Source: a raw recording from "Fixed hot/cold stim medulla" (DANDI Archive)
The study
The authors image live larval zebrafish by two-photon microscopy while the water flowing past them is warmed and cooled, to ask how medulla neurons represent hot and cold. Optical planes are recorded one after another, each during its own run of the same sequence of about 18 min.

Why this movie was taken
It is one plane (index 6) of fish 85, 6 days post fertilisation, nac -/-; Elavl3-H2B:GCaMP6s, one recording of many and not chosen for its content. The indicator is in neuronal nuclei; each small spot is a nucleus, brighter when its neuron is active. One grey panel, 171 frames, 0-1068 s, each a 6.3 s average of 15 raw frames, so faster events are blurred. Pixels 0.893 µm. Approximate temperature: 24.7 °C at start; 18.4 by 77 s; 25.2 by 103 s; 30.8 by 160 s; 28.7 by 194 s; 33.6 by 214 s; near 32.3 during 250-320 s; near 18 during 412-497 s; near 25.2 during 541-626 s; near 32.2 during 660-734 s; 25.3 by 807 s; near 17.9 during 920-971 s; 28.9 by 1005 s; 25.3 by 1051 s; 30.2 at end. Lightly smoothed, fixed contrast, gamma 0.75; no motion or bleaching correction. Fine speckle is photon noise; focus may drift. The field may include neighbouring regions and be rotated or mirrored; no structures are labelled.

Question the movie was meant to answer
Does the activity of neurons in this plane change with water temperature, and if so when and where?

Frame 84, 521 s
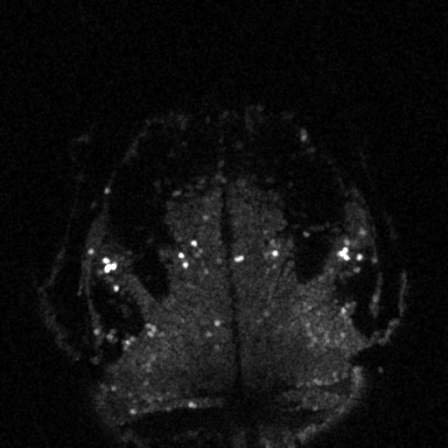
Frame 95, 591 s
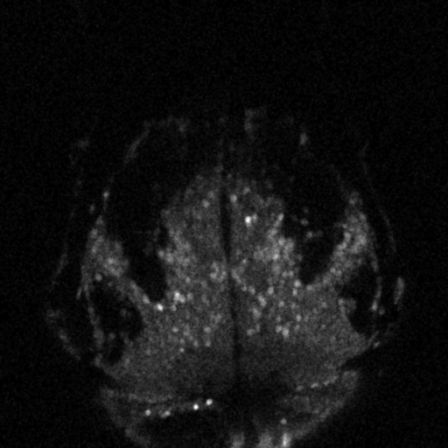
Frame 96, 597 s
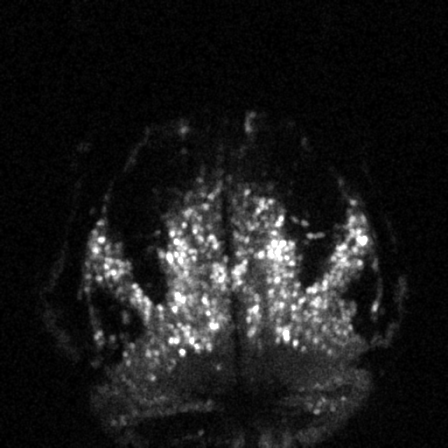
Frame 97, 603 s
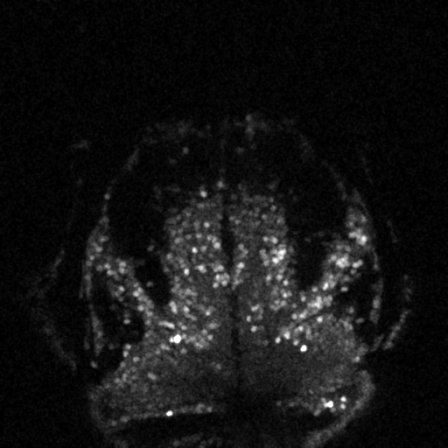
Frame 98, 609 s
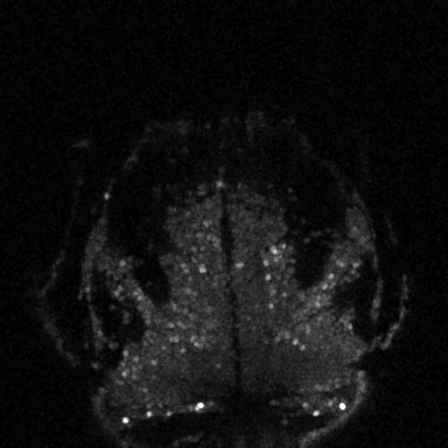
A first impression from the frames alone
The plane-wide burst stops at a sharp transverse border shared by both halves. At 597 s nearly every nucleus in both medial columns and lateral bands is bright, but the signal ends abruptly along a roughly straight transverse line at the same level in both halves. The tissue beyond it, and much of the dense lateral cold cluster, stays dim although nuclei there respond at other times. The same border is already hinted at 591 s and remains at 603 s. Inference: an arousal or motor signal may be confined to one brain division or set of segments, so the line could mark a functional boundary that the unlabelled anatomy does not show. The earlier notes describe incomplete participation but not this edge.

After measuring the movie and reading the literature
Hindbrain-wide burst stops at a front border
In one young zebrafish, a brief burst lit about three quarters of the responsive nerve cells on one side of a line across the brain but only about one in seventeen beyond it, although the cells beyond were present and active at other times.

Two tests that the interpretation needs could not be run: atlas registration and tail recording. What follows is therefore a regional limit of recruitment in one fish, with its anatomical name and cause untested.

Near 597 s, with water steady at 25.2 C, nuclei in the tapering part of this plane brighten together and fade within three frames. Choosing nuclei without the burst frames, 179 of 233 responsive nuclei on the tapered side join and 6 of 103 beyond a line across both halves. Matching baseline brightness leaves 147/188 against 6/81. The best dividing line scores 0.71, against at most 0.36 in 82 other active frames. The line was drawn on this frame, so the count is partly circular. The first reader's observation stands, though the edge at 603 s is weak (score 0.29).

Several measurements narrow it. The straight medial stretch coincides with dimmer, mostly quiet tissue, and activity without the burst falls at the same rows. Cold frames also favour the tapered side, less strongly. The right lateral cold cluster mostly joins (14/18), and the left one joins in part (6/20). The lateral tissue beyond is the better test: 4 of 69 responsive nuclei join.

The strongest evidence is plane 3 of the same fish, where tissue beyond an oblique line is as bright and, in cold, at least as active (f68 52% v 39%). A line fitted on either of two bursts predicts the other: 42/78 v 2/56 and 50/82 v 4/52 in the left half. In the right half it is 42/83 v 1/17 and 51/72 v 7/28, but the line there is poorly placed, and at f96 participation fades over tens of pixels. Plane 0 adds one burst, 49/101 v 3/19, with little tissue beyond. In all, 4 of 4 such bursts in 3 planes of one fish show the limit. Plane 9 and fish 91 had no such burst; fish 90's two hot-water events reached the broad end without an edge.

Raster, saturation and motion do not explain it. Averaging 15 raw frames cannot create the spatial edge but could hide brief or delayed participation beyond it.

A motor or arousal event sparing cerebellum or rhombomere 1 is my inference from shape and timing. The nearest paper opened, PMC4841782, maps spontaneous motor signals prominently to hindbrain but also finds some in cerebellum. What remains new is the single-event edge, and that cold-responsive nuclei follow it (101/129 v 1/41). No source paper was found.

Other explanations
1. Absence or poor visibility of nuclei beyond the edge: about 12% as the whole explanation, a contributor medially in plane 6.
For: baseline is about a third lower there and few medial nuclei ever respond.
Against: baseline texture similar (0.085-0.086 v 0.090-0.103); baseline-matched counts keep the edge, 147/188 v 6/81; 4/69 lateral responsive nuclei join; plane 3 tissue beyond is bright and active.

2. Rostral side simply less active in general: about 10%.
For: plane 6 cold frames also favour the tapered side.
Against: plane 3 cold frames do not; the best-line score is 0.71 at f96 v at most 0.36 in 82 other frames.

3. Raster, gain or motion artefact: under 3%.
For: the line lies nearly along scan rows.
Against: background rows do not change; edge differs by 12 px between halves; oblique in plane 3; shift at f96 about 1 px, at f97 about 3 px, registered before measuring.

4. Saturation or display: under 3%. 0.4% of pixels saturate at f96, which can only understate the bright side.

5. Temperature response: under 5%. Water steady at 25.2 C; map unlike the cold map.

6. Suppression of the rostral side: about 5%. Rostral nuclei in plane 3 fell through f84-87, but were already falling after cold and did not rebound.

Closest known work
Nearest: PMC4841782 (opened): whole-brain maps of spontaneous fictive swimming, including H2B-GCaMP6f. Prominent directional motor signals in hindbrain (rhombomeres 2-6); untuned or weakly directional signals in the cerebellum. Same: spontaneous motor activity prominent in hindbrain. Different: regression maps over many swims, not single events; no edge analysis in the passages read. It also reports cerebellar motor signals, which does not favour a fully spared cerebellum.

PMC6134141 (opened): hindbrain imaging with tail recording. Swim cluster in the medial engrailed1b/glycinergic stripe over several rhombomeres; pixels reduced during stimulus motion mostly in cerebellum. Same: swim-locked hindbrain activity, different cerebellar behaviour. Different: visual drive, no sharp border in the passages read.

PMC12393609, PMC10545542, PMC11255392, PMC5444900: search abstracts only, not opened.

Left as new: the single-event edge with counts, and that cold-responsive nuclei follow the edge too.

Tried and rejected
Selection bias: nuclei re-chosen without burst frames, edge stays. Baseline difference: matched, edge stays. Raster: background rows unchanged. Saturation and motion. A second burst in the main plane: none; best matches outside f95-97 reach r=0.25. Negative dF/F beyond the edge in plane 3 at f87 was a falling post-cold baseline. Fish 90 events as repeats: not supported. Not possible: atlas registration, tail recording, raw frame order within 6.3 s. Averaging 15 raw frames cannot move brightness across tissue, but can hide brief or late participation beyond the line and the order of spread; one optical plane per run also means the border's 3D shape is unseen.

